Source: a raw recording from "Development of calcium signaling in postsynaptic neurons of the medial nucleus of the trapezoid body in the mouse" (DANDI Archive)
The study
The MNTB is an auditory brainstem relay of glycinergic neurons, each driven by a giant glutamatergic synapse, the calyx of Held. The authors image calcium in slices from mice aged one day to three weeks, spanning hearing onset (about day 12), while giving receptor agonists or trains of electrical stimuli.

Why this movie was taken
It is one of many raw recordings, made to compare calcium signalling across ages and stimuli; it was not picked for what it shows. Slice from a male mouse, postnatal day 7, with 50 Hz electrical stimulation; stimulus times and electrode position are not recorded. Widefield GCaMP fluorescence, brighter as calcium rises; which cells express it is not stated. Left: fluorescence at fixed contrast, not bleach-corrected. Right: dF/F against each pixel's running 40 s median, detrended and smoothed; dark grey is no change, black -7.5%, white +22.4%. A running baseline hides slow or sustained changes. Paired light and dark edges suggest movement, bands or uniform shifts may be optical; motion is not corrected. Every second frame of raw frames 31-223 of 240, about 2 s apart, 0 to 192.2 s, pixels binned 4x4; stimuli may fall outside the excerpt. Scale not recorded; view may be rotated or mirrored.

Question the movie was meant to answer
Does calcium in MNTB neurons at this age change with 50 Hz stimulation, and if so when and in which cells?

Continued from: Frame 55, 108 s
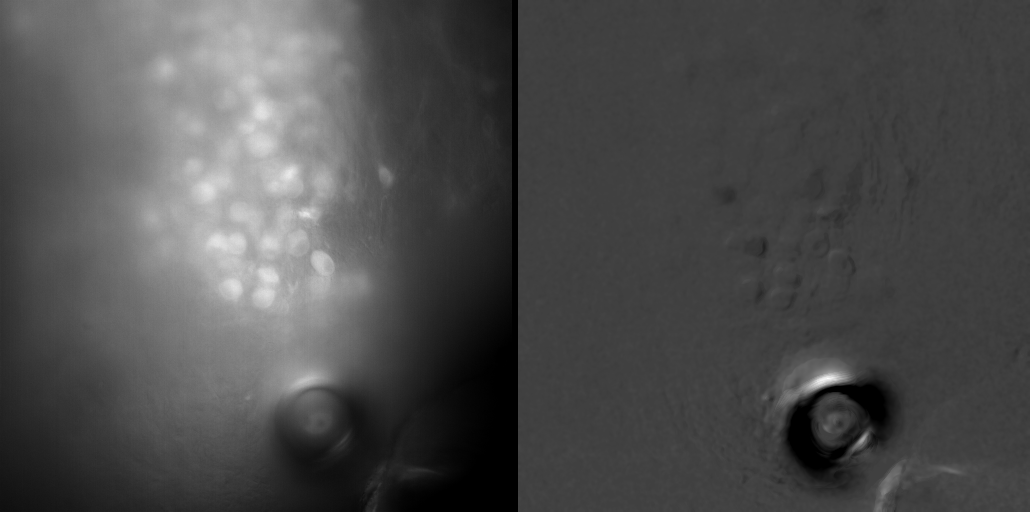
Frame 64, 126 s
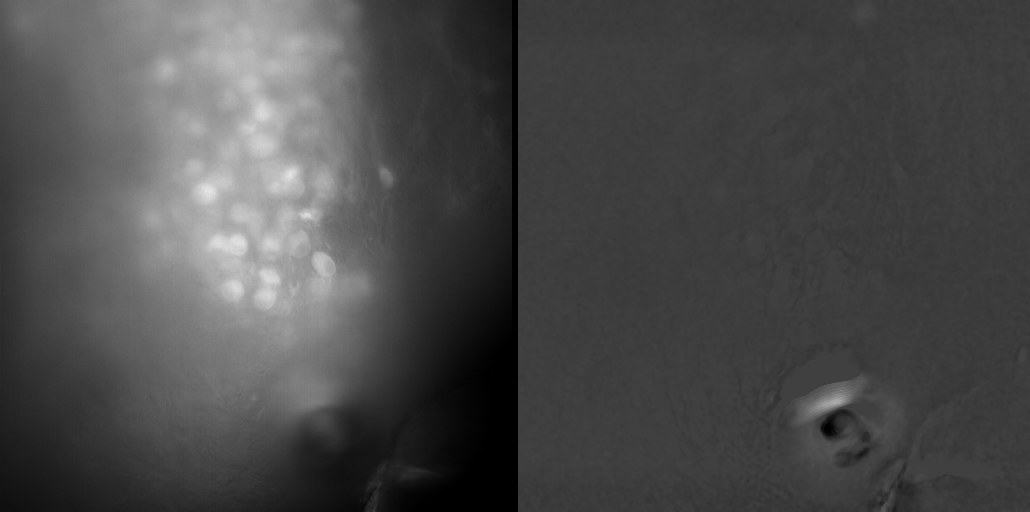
A few individual principal neurons now build up calcium slowly while the group stays quiet through 126 s. The boundary soma climbs from about 2% above its surroundings at 104 s to about 6% by 126 s. A best-focused neuron near it starts to brighten at about 114 s and gains roughly 3% by 126 s as an evenly filled cell. Its dark disc at 112 to 116 s was thus not a calcium drop but a baseline pulled up by its later brightness. The cell deep in the less-focused half moves the other way, decaying slowly toward 3%. Cells rising and falling at the same moment cannot be explained by one shared movement or focus change.

Onsets 10 to 20 s after the group response are too late for direct synaptic drive by a single brief train. Continued firing, metabotropic signalling and store release are possible causes, but they are guesses.

At the cluster's far end, a faint, soma-sized patch brightens by 124 s and persists at 126 s without an obvious opposite rim, probably another deep neuron. The rims elsewhere fade by 126 s as displacement relaxes, and the bubble continues to shrink or defocus.

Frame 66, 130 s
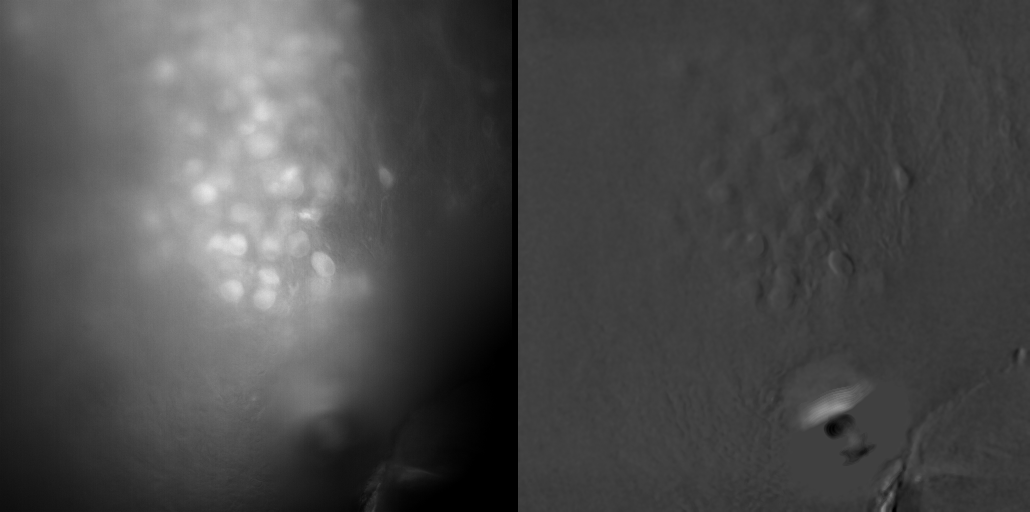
The same two principal neurons keep gaining calcium through 130 s, with no new group transient: the boundary soma is about 6 to 7% above its surroundings, and the best-focused neuron near it has gained about 4%, both as whole, rounded cells. In dF/F they barely stand out, because a rise this slow is absorbed by the running baseline. The dimming at 128 s is not clearance, because it darkens cells and cell-free tissue alike in straight bands and is gone 2 s later.

The slice has also moved through its recent median position. Rims that were nearly absent at 126 s return by 128 s and sharpen by 130 s on the somata, the lone cell, the fibres and the tissue edge together, which calcium entry into individual neurons would not produce.

The soma-sized patch at the cluster's far end is fainter by 130 s and hard to separate from these edges, so a small load being cleared in one deep neuron remains only a suggestion. The bubble's dark core keeps shrinking, and its continued fading or defocusing brings no group response.

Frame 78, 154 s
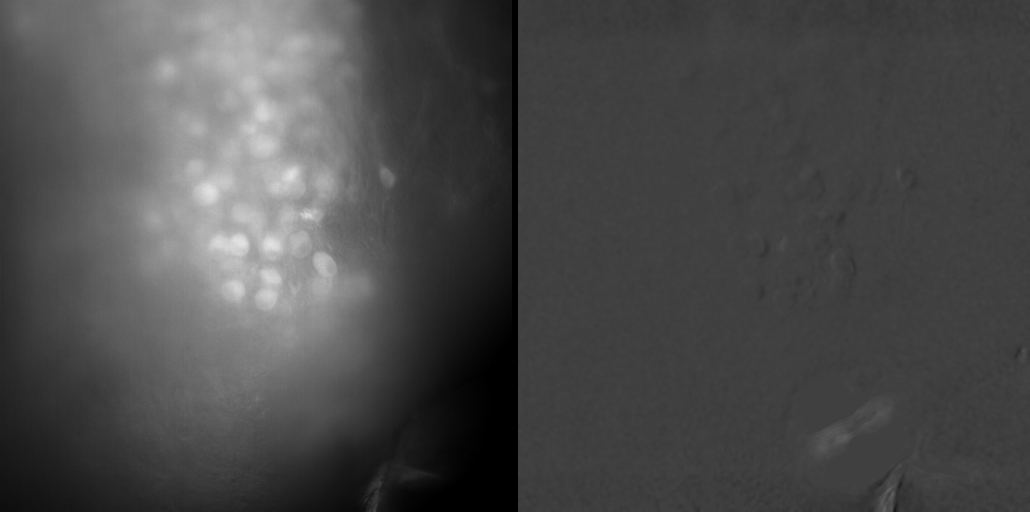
Slow calcium rises pass from cell to cell among the principal neurons, with no group transient through 154 s. The boundary soma peaks at nearly 7% above its surroundings around 136 s and starts to fall. The best-focused neuron near it peaks at about 5% between 136 and 144 s, then declines. Its next neighbour toward the fibres begins to rise at about 132 s and reaches nearly 5% by 152 s. One neighbour falling while the other rises cannot come from a shared drift or focus change, so these are probably separate calcium events lasting tens of seconds. The faint filling of a soma at 138 s in dF/F is only a trace of this, flattened by the running baseline. A deep soma at the cluster's far end also brightens by 154 s.

The staggered onsets argue against synchronous calyx drive. Prolonged firing, store release or slow signalling between the cells are possible, but untested here.

Rims on the somata, lone cell and fibres still come and go together with slice drift. The bubble's dark core is almost gone by about 150 s; the light streak left there is likely tissue being uncovered against a low median. The somata show no obvious swelling.

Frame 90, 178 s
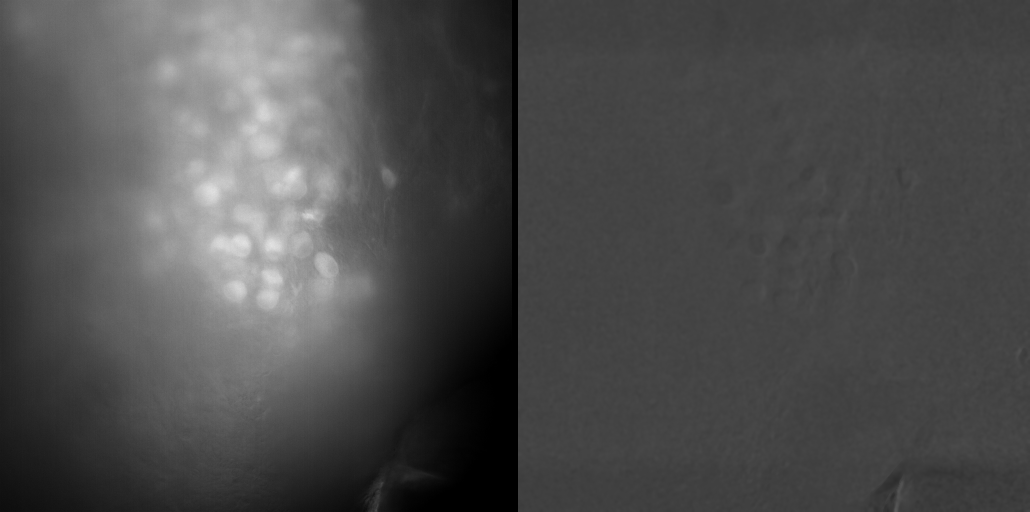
The principal neurons show no group transient through 178 s, but the slow single-cell calcium events continue to turn over. The neighbour nearer the fibres peaks at about 5% above its surroundings near 160 s and then falls. The first neighbour and the boundary soma keep falling, to about 2.5 and 5%, still above their levels before the 92 s response. From about 166 s another soma, just behind this pair toward the less-focused half, begins to brighten and gains nearly 2% by 176 s. The slow return over tens of seconds suggests that entry fades gradually while pumps and exchangers work, since the same tissue cleared the group load within a few seconds. The rounded outlines show no swelling.

The rims on the somata peak at 158 s, vanish by 166 s and return from 170 s with light edges where several had dark ones. The cluster and lone cell have shifted together slightly toward the fibre side, so slice drift explains this reversal better than calcium entering one side of each neuron.

The light streak where the bubble lay moves toward the slice edge by 166 s and fades by 178 s. It never enters the cluster, so an optical remnant is likelier than a glial calcium wave.

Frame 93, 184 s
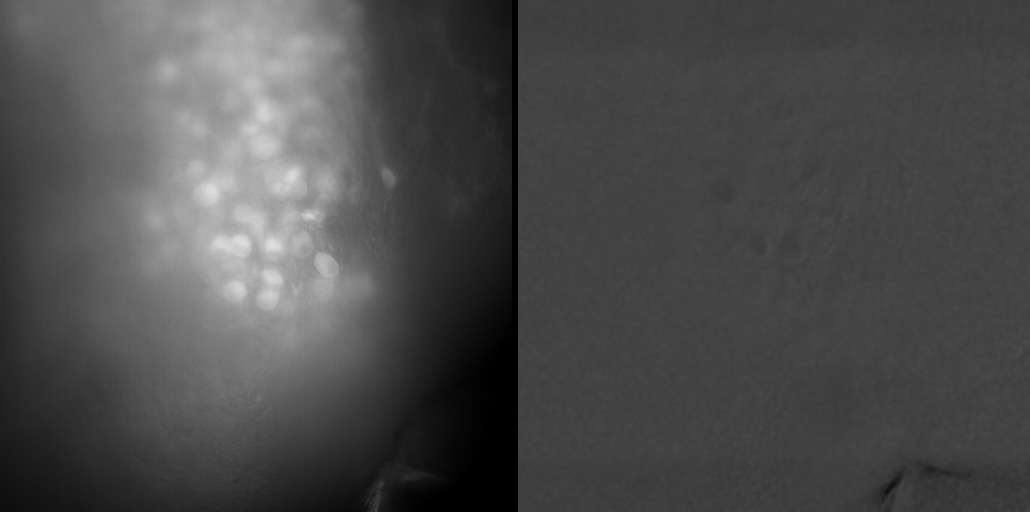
The principal neurons that had loaded calcium slowly are still recovering at 184 s, while one more soma is rising. The two neighbouring best-focused neurons and the boundary soma look like even dark discs in dF/F because their raw signals are coming down from slow peaks; all three remain about 2 to 4% above their levels before the 92 s response. They are clearing calcium, not dropping below rest, so neither inhibition nor loss of resting activity needs to be invoked.

The soma just behind the pair has brightened to nearly 5% above its surroundings as a rounded, soma-sized spot. Its rise alongside the others' fall argues against a shared focus change, which would be the natural rival because the sharpest cells are the ones dimming. Light from this cell may also explain some of the pale border near the discs.

Meanwhile the one-sided rims on other somata, the lone cell and the fibres fade. The slice edge darkens sharply by 184 s, so the tissue is still shifting. No group of neurons loads together as it did at 92 to 96 s.

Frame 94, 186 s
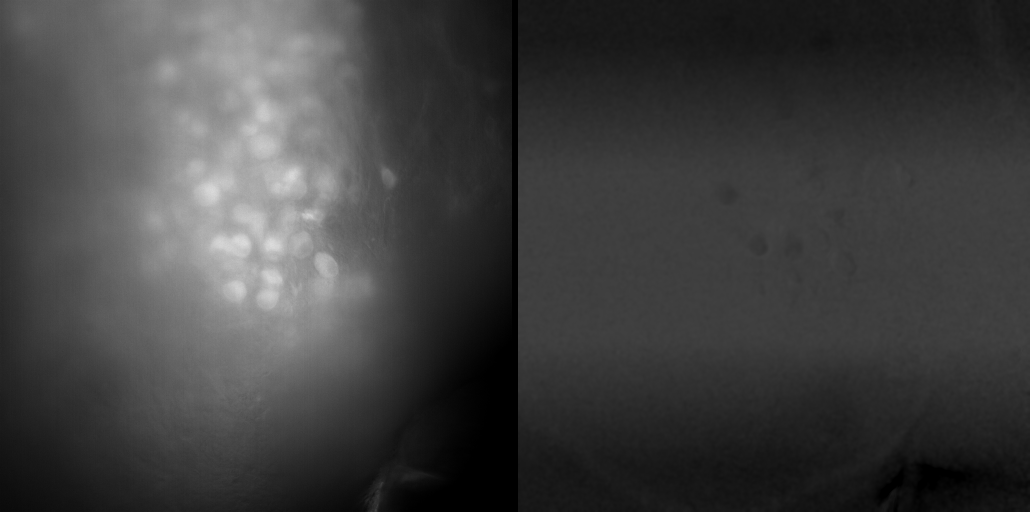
The slow calcium recovery continues at 186 s in the two neighbouring best-focused neurons and the boundary soma, which keep fairly even, whole-cell dips in dF/F. Their raw GCaMP signals are still above the levels they had before the 92 s response, so the dips show decline from a recent high. A best-focused neuron nearer the fibres darkens mainly along one edge, as movement would make it do.

The soma just behind the pair keeps brightening. Since its rise spans many seconds, the running baseline hides it, and dF/F shows only the falling cells. These cells lie in the stretch of tissue that stays near baseline, so their changes are separate from the broad dimming on either side, which crosses neurons and cell-free tissue in straight bands and is not calcium clearance.

Neighbours changing in opposite directions support calcium over defocus, although the slice edge stays sharply dark and some shift persists. No new group rise appears.

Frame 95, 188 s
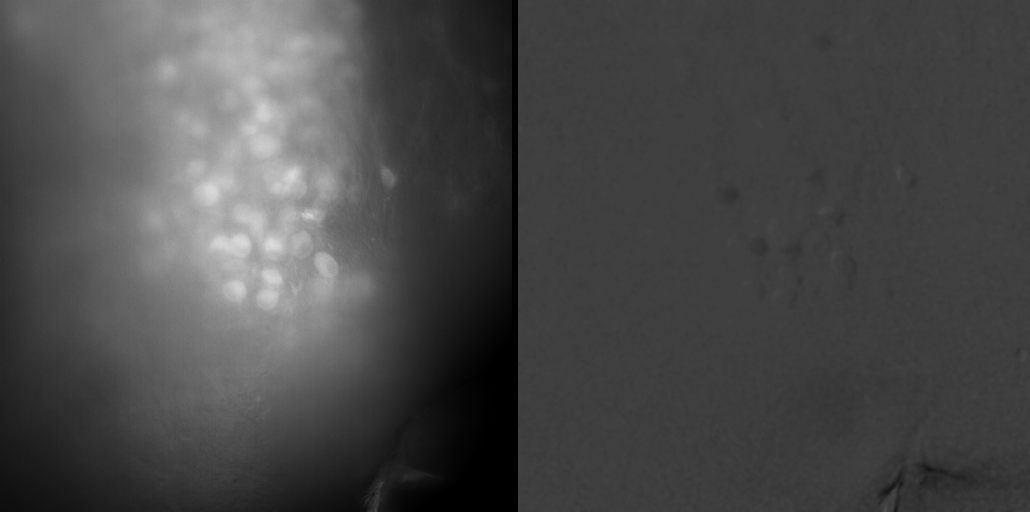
The slow single-cell calcium decline outlasts the banded dimming, which disappears by 188 s across cells and cell-free tissue alike. The neighbour nearer the boundary soma and the boundary soma itself remain fairly even discs in dF/F; the neighbour nearer the fibres is patchier. All three are still brighter in raw signal than before the 92 s response. A faint, soma-sized dip also stands out at the cluster's far end, where the dark band could have hidden it at 186 s. That deep soma had brightened between about 150 and 168 s, so it too is probably returning toward rest.

The soma just behind the pair stays high and is still edging upward, so calcium is not falling everywhere.

Light and dark edges are returning on the oval soma, the lone cell and their neighbours, and the slice edge is still dark, so the tissue is moving again. That adds edges to cells but does not explain one neuron rising beside others that fall. No group recruitment by a train appears.

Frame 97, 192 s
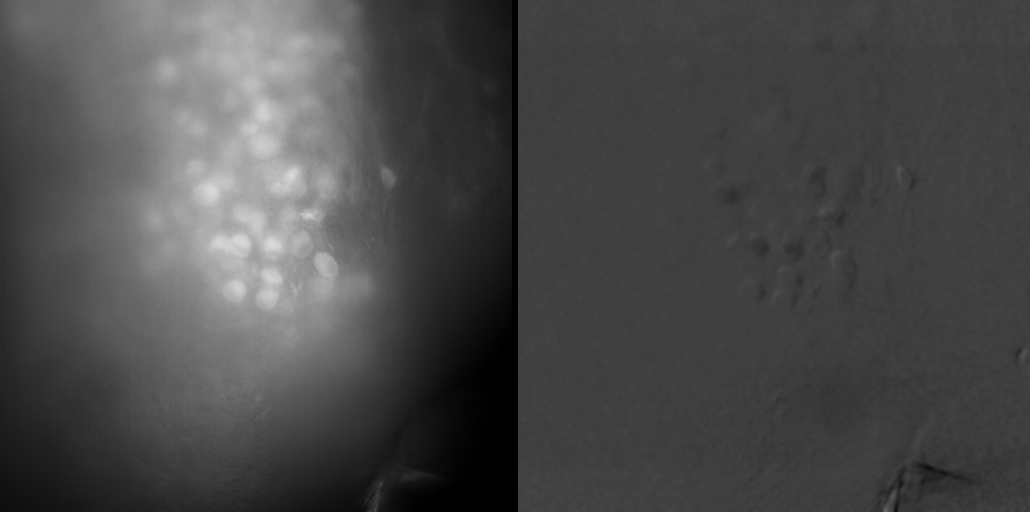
The principal neurons end the excerpt with no new group rise, but several still hold raised calcium. The boundary soma and the neighbour nearer the fibres remain nearly 4% above their levels before the 92 s response, and the other neighbour about 2%; all are still falling, so dF/F shows them as dark discs. The soma just behind the pair has risen to about 5%. The same light-dark edges strengthen together on other somata, the lone cell and the fibres, as a shared displacement would produce, and the dip at the cluster's far end flattens.

Over the whole excerpt, calcium changed in two ways. At 92 to 100 s many neurons and the tissue around them loaded and cleared together, starting before the bubble was visible and at the same sample as in companion recordings; this is probably the response to the 50 Hz train. Afterwards a handful of neurons, two of them strong responders at 94 s, carried slow elevations lasting tens of seconds at different times. The movie does not show what sustained them, and it does not record the stimulus time directly.

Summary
Each principal neuron in the MNTB is normally driven by one calyx of Held, and in rodents one input already outweighs the others by about postnatal day 5 (PMC7689866). From other work, glutamate release lets calcium in through voltage-gated and glutamate-receptor channels, then buffers, pumps and exchangers clear it, so a 50 Hz train should show in GCaMP as a summed whole-soma rise.

From 0 to 90 s no group of somata filled in; paired rims on neurons, fibres and slice edge moved together, indicating drift, and one blurred soma crept up by about 2%. At 92 s many somata and the tissue around them brightened, first beyond the fibres, reaching 15 to 17% across the cluster at 94 s, about half that at 98 s and 3 to 4% at 100 s. A bubble became visible only at 94 s. Two somata stayed elevated after the group had recovered. One of these rose again from about 106 s, and three more near it rose in turn from about 114, 132 and 166 s, each for tens of seconds. The dark discs near the end are slow recovery from these elevations. The somata kept their rounded outlines.

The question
Probably yes. Calcium rose from 92 s in many principal neurons, most clearly in the less-focused half, along the fibre border and in the lone cell, with a peak at 94 to 96 s and near-complete decay by 100 s. Discrete whole somata had risen before the bubble was recognisable. Two companion recordings with the same excerpt timing, one at 100 Hz from the same animal and without a recognisable bubble, brighten at the same sample, which ties the event to the protocol. The stimulus time is still inferred, not recorded. The diffuse rise, movement and bubble blur which best-focused cells responded, and brief responses may have been missed. Without a receptor blocker, synaptic drive cannot be separated from direct excitation by the electrode.

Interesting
1. Tissue beyond the fibres had reached about four fifths of its peak rise at 92 s, against about a third in the cluster, and it fell sooner. Axons may be driven first and load their target somata, or the electrode may lie on that side. Confidence in the order is moderate, in the cause low. Test with faster imaging, a known electrode position and glutamate-receptor blockers.

2. A few neurons carried slow calcium elevations, one after another, for up to a minute and a half after the group response. One neighbour fell as the next rose, so shared drift or focus is unlikely. Prolonged firing, metabotropic signalling or store release could sustain them. Confidence that calcium changed is moderate, in any mechanism low. Test with repeated trials without stimulation, tetrodotoxin, metabotropic blockers and store depletion, alongside cell-attached recording.

3. Some sharply focused somata show a bright rim and dimmer interior, while others look filled. GCaMP may be excluded from some nuclei, or cell health, expression or focal depth may differ. Confidence is low to moderate. Test with confocal sections, a nuclear stain and patch recordings comparing resting calcium and calyx-evoked responses.

